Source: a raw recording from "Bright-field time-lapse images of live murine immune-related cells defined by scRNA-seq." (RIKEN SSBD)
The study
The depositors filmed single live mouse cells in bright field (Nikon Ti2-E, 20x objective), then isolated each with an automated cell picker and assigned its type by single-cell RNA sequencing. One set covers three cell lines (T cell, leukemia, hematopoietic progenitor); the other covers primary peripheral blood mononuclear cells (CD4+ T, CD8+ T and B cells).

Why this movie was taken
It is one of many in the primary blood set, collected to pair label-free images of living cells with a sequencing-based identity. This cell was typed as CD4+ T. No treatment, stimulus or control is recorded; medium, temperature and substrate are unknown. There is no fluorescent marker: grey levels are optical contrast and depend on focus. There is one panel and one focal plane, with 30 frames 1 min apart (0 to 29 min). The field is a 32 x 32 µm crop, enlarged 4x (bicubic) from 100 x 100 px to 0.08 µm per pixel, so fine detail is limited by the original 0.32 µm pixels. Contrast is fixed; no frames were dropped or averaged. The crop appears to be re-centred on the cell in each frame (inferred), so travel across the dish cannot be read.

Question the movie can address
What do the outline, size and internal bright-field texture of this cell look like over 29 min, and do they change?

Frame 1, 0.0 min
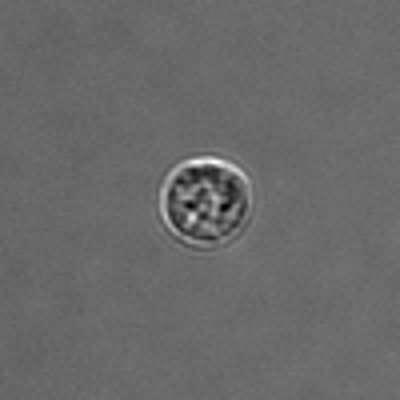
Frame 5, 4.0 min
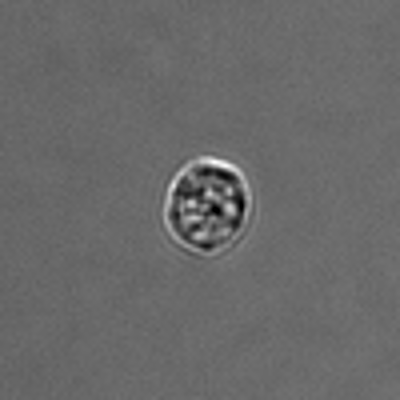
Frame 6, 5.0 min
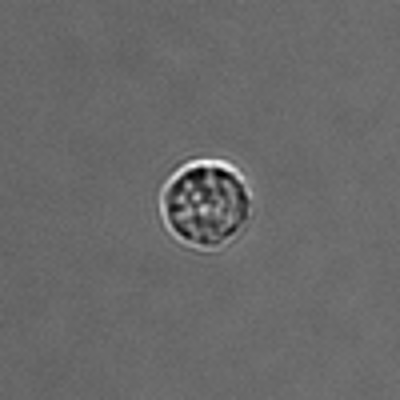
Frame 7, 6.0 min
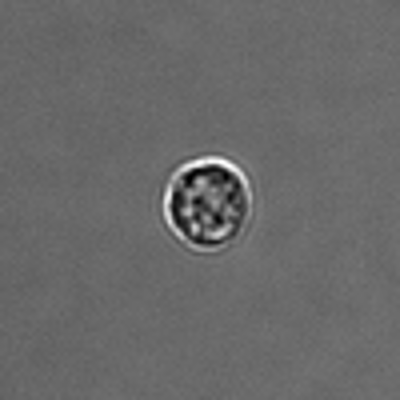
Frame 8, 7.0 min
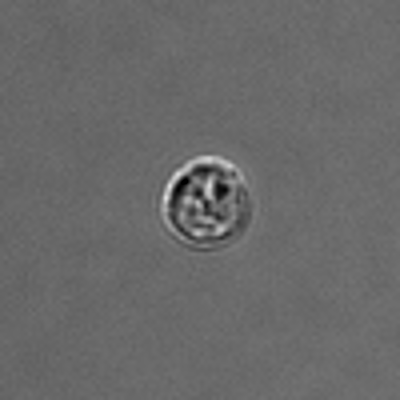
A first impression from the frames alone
The cell seems free to turn yet confined sideways, as if loosely tethered or sitting in a shallow dimple. The frames show an interior pattern usually lost within a minute. The earlier measurement against the fixed background keeps the centre within 2 µm of one place for 29 min. Assuming a free 7 µm sphere in water-like medium, Stokes-Einstein gives roughly 40 degrees rms thermal turning per axis per minute, enough to scramble the texture without active remodelling. The same formula gives roughly 20 µm rms drift in the plane over 29 min, or roughly 10 µm if a nearby surface greatly increased drag. Sideways movement is therefore far more limited than turning appears to be. Inference: a small flexible adhesion, such as a few microvilli or one tether, or a concave well floor holds the cell in place while the body swivels. Passive turning is thus a quantitative rival to the restless-cortex reading for texture, and for outline too if the cell is irregular.

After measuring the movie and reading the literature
T cell stays put while its texture changes
One blood T cell jiggled within about two micrometres of one spot for half an hour, far less than a loose cell should drift, but the film cannot show whether its changing interior pattern means turning, reshaping, or partly an averaging of images.

Untested first: the claim needs a 3D rotation measurement, fixed cells or beads in the same dish, and an image of the contact. None exists here. The one rotation test possible, in-plane matching, came out against turning about the optical axis: 0.49 against chance 0.45, with synthetic rotations recovered at 0.93 or better.

What is seen is restraint. A loose sphere of this size in water-like medium would drift 12-25 um in 29 min. The crop follows the cell, but its fixed background allows that to be undone; 435 of 435 frame pairs agree. Against it this CD4+ T cell stays within 2.2 um, and its mean squared displacement is flat from the first minute. No simulated free cell with D of 0.01 um2/s or more did so; at 0.001, 28% did, so very high drag is an escape. Of three trackable siblings, two stay local (one after sliding 2.5 um, one with slower 5-um excursions) and one, plate7_15, travels 53 um. Two more could not be tracked.

The interior pattern has almost no memory after a minute: 0.361 at 1 min, 0.336 at 5 min or more, p = 0.09, though frames 8-10 keep some. Five of five siblings also lose nearly all, keeping a small significant excess, including the traveller. Texture loss is thus not a sign of a held, swivelling cell. Thermal turning of 28-47 degrees per minute would suffice if the cell were free, but siblings also deform and protrude, so active movement is at least as likely.

Could the imaging do it? In plate5_88 five frames show translucent doubles whose strengths add to about one cell in fits, suggesting that stored frames average several shots or planes; the record mentions none. A simulation of such averaging with the observed jitter lowers correlation only to 0.59-0.66, so it can contribute but does not alone explain 0.36. Texture loss in the main movie does not follow rim-contrast change or step size. Cropping cannot create the confinement, since it was reversed, but stage repositioning could create the jitter with a firmly fixed cell, so looseness is unproven. The background may be locked to camera or dish; cross-movie comparison did not decide.

A soft spring of about 1e-8 N/m fits the jitter without proving a tether; no tether or dimple is visible. The record has no paper (searches 19, 25, 32). The nearest work opened, PMC8880896, describes lymphocytes pivoting on sustained adhesions; only the jitter size and texture-loss time of this cell are new. The result is mainly a caution against reading activity from texture alone.

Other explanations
1. Active reshaping and internal movement in a held cell, 0.4 as main cause of texture loss. For: plate5_76 protrudes and changes shape, plate8_1 deforms, main outline bulges at frames 3 and 21. Against: main aspect ratio stays 1.02-1.14; no nuclear or cortical marker.
2. Averaging of several exposures or focal planes within a frame, 0.15 as main cause, likely a contributor. For: in plate5_88 frames 5, 6, 11, 12 and 13 show translucent doubles; fitted strengths 0.62+0.50, 0.53+0.73, 0.34+0.85 sum to 1.1-1.3, about one cell (single-cell frames 0.8-1.2), not two. Against: simulated averaging of an unchanging texture with 0.65-um jitter leaves NCC 0.59-0.66, not 0.36; only about 1 um of jitter within a frame brings it to 0.43-0.45. Rim-contrast change and step size do not predict texture loss in the main movie (rho -0.07 and -0.03). The record says one plane, and no averaging in preparing the files. No clear doubling in main; a second cell in plate5_88 is not fully excluded.
3. Stage repositioning causes the 0.65-um jitter and the cell is firmly fixed, 0.35 for the jitter. For: white jitter of similar size in plate8_1. Against: no common step correlation between main and plate7_15 (0.05, -0.21), but simultaneity is unknown.
4. Concave floor, 0.1: needs a curvature radius near 20 um under assumed density; no wall seen.
5. Stage or camera following the cell, under 0.05, because a sibling travels 53 um against the same kind of pattern. Remainder of texture cause, 0.2: focus change or mixtures not separable.

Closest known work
Nearest: PMC8880896 (opened by passages), a model that summarises experiments where B cells on fibronectin float, step or pivot around sustained adhesions with low displacement. Same: lymphocyte held near one place while its body moves. Differs: actin-driven on a defined matrix, no passive 3D turning and no bright-field texture. 
PMC5895587 (opened by passages): B cell line and primary B cells on collagen IV or fibronectin, heterogeneous displacement. 
PMC5491521 (opened by passages): bacteria in confined Brownian motion on reversible tethers, MSD levelling within 10 s, amplitudes tens of nm. 
PMC6706139 (opened by passages): Jurkat cells float freely unless held by agarose, like the traveller and unlike this cell. 
PMC11355451 (opened by passages): stage jitter between frames in multi-sample imaging, supports rival 3 in general only. 
PMC10036606 (not opened, abstract): T cell microvilli form contacts below 0.5 um. 
PMC5349612 (not opened, abstract): rotation tracking of rolling cells. 
Left as new: only a measured 0.65-um jitter and 1-min texture loss for an unlabelled blood T cell on an unknown surface.

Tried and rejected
In-plane rotation matching: no gain over chance, working positive control. Shared pattern between movies: cross-NCC maxima 0.26-0.34, no larger than the negative extremes, so camera-locked and dish-locked background are not separated; sub-pixel residual SD is 0.07-0.09 px in all four trackable movies, including the traveller, which fits either a still stage or a camera-locked pattern. Common stage jitter: none, simultaneity unknown. One pinned edge: edge SDs 0.50-0.89 um, none clearly fixed. Tracks of plate5_88 and plate5_76 in a check discarded, too few registered pairs. My earlier statement that averaging could by itself produce a new texture each minute was cut back after the simulation in a check.

